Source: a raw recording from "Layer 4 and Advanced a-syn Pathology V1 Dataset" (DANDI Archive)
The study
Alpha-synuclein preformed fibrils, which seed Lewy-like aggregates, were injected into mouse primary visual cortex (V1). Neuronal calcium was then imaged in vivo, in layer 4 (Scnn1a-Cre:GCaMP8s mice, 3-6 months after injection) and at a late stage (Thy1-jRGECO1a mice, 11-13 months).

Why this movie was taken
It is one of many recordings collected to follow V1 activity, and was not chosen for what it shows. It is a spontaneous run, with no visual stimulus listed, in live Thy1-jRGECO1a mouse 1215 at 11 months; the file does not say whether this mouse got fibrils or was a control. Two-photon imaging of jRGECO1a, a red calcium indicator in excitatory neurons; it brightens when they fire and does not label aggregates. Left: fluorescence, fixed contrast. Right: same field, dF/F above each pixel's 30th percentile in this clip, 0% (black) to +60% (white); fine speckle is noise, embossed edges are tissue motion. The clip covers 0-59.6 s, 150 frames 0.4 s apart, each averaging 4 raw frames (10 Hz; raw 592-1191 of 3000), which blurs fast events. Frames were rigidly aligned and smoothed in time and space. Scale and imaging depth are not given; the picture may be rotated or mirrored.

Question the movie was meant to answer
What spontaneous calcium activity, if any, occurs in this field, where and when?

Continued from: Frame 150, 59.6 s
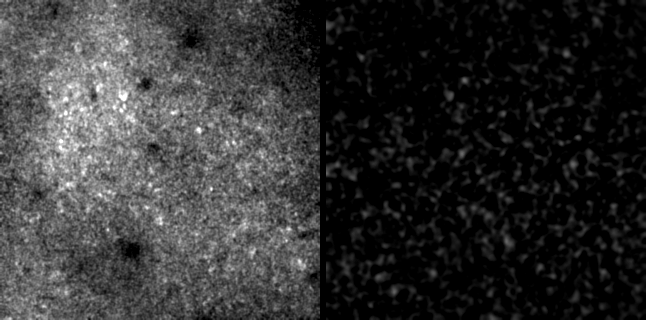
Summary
Excitatory neurons in this cortex fired in brief, staggered bursts. Spiking admits calcium, which brightens jRGECO1a, and the signal fades as the cell clears it; the indicator halves within about 0.2 s after visual responses in other Thy1-jRGECO1a mice (PMC6181368), so signals lasting seconds imply repeated firing. Many compact profiles, probably somata or thick dendrites, rose and fell within about 1-2 s (10.0-10.8, 16.0-16.4, 28.0 and 39.6-40.0 s).

Two separate cells lie near the largest vessel. One, against its wall, was active at about 18.8-23.6 s and again at 53.2-53.6 s. The other, a rounded cell about four cell widths away, was active around 6.4, 14.4-15.2, 28.0-29.6, 34.0-38.4, 45.6-48.0 and 56.0-57.6 s. Its signal slides by about half a cell width as the tissue moves, probably because the plane cuts another part of it. A ring-like soma across the field also fired repeatedly, best seen at 39.6-40.0 and 47.6-49.2 s.

Larger diffuse rises (12.0, 14.4, 28.0-29.6, 36.4, 38.0, 46.0 and 55.2-55.6 s) mostly came with changing puncta and vessel outlines, so movement in depth probably contributed. Strong compact signals were about five times as frequent per second in these displaced periods as in steady tissue, so some are probably structures brought into focus. By 59.6 s the field was almost silent.

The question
The movie answers this partly. Spontaneous activity occurs: staggered transients in single profiles scattered across the field, several recurring at the same place. The strongest evidence comes from steady tissue: the cell against the largest vessel at 18.8-23.6 s, the rounded cell at 34.0-35.2 s, and the ring-like soma at 39.6-40.0 s and in its fall after 48.0 s. The rounded cell stayed dark in displaced tissue at 12.4-13.6 s and lit only at 14.0 s, so movement alone does not explain its later signals. Weak one-sided neuropil rises at 4.0-4.8 and 7.6-8.0 s came without visible pattern change and may be real. Field-wide synchrony is not established, because the largest rises, as at 55.2 s, show strong focal change. Averaging, motion and display limits prevent spike or cell counts, and pathology cannot be inferred.

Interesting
1. A few places were active repeatedly: the two cells near the largest vessel, the ring-like soma across the field and a body cut by the field margin. They could be unusually excitable or strongly driven neurons, or simply easier to see. Confidence is high for recurrence and low for any link to the vessel, since other sites far from it recurred too. Volumetric tracking of identified somata over longer runs, relating event rate to vessel distance, would test it.

2. Ring-like cells in the dense neuropil at 18.4 s, probably somata with indicator-poor nuclei, stay near baseline in dF/F, yet one such cell rose at 43.6 s. The others could be silent, or have responses hidden by bright resting signal, including indicator trapped in lysosomes (PMC4846379). Confidence is moderate that they were quiet then and low on the cause. Visual stimulation or simultaneous targeted electrical recording would show whether they spike and the indicator reports it.

3. Diffuse rises recur with focal shifts, but not in fixed proportion: at 12.0 and 36.4 s the field brightened with little pattern change, whereas at 57.2 s strong displacement came with a smaller rise. Locomotion or arousal could move the brain and also activate cortex. Confidence is high for movement and low for a neural component. Recording running and pupil size, with fast multi-plane imaging and a calcium-insensitive reference label, would separate them.

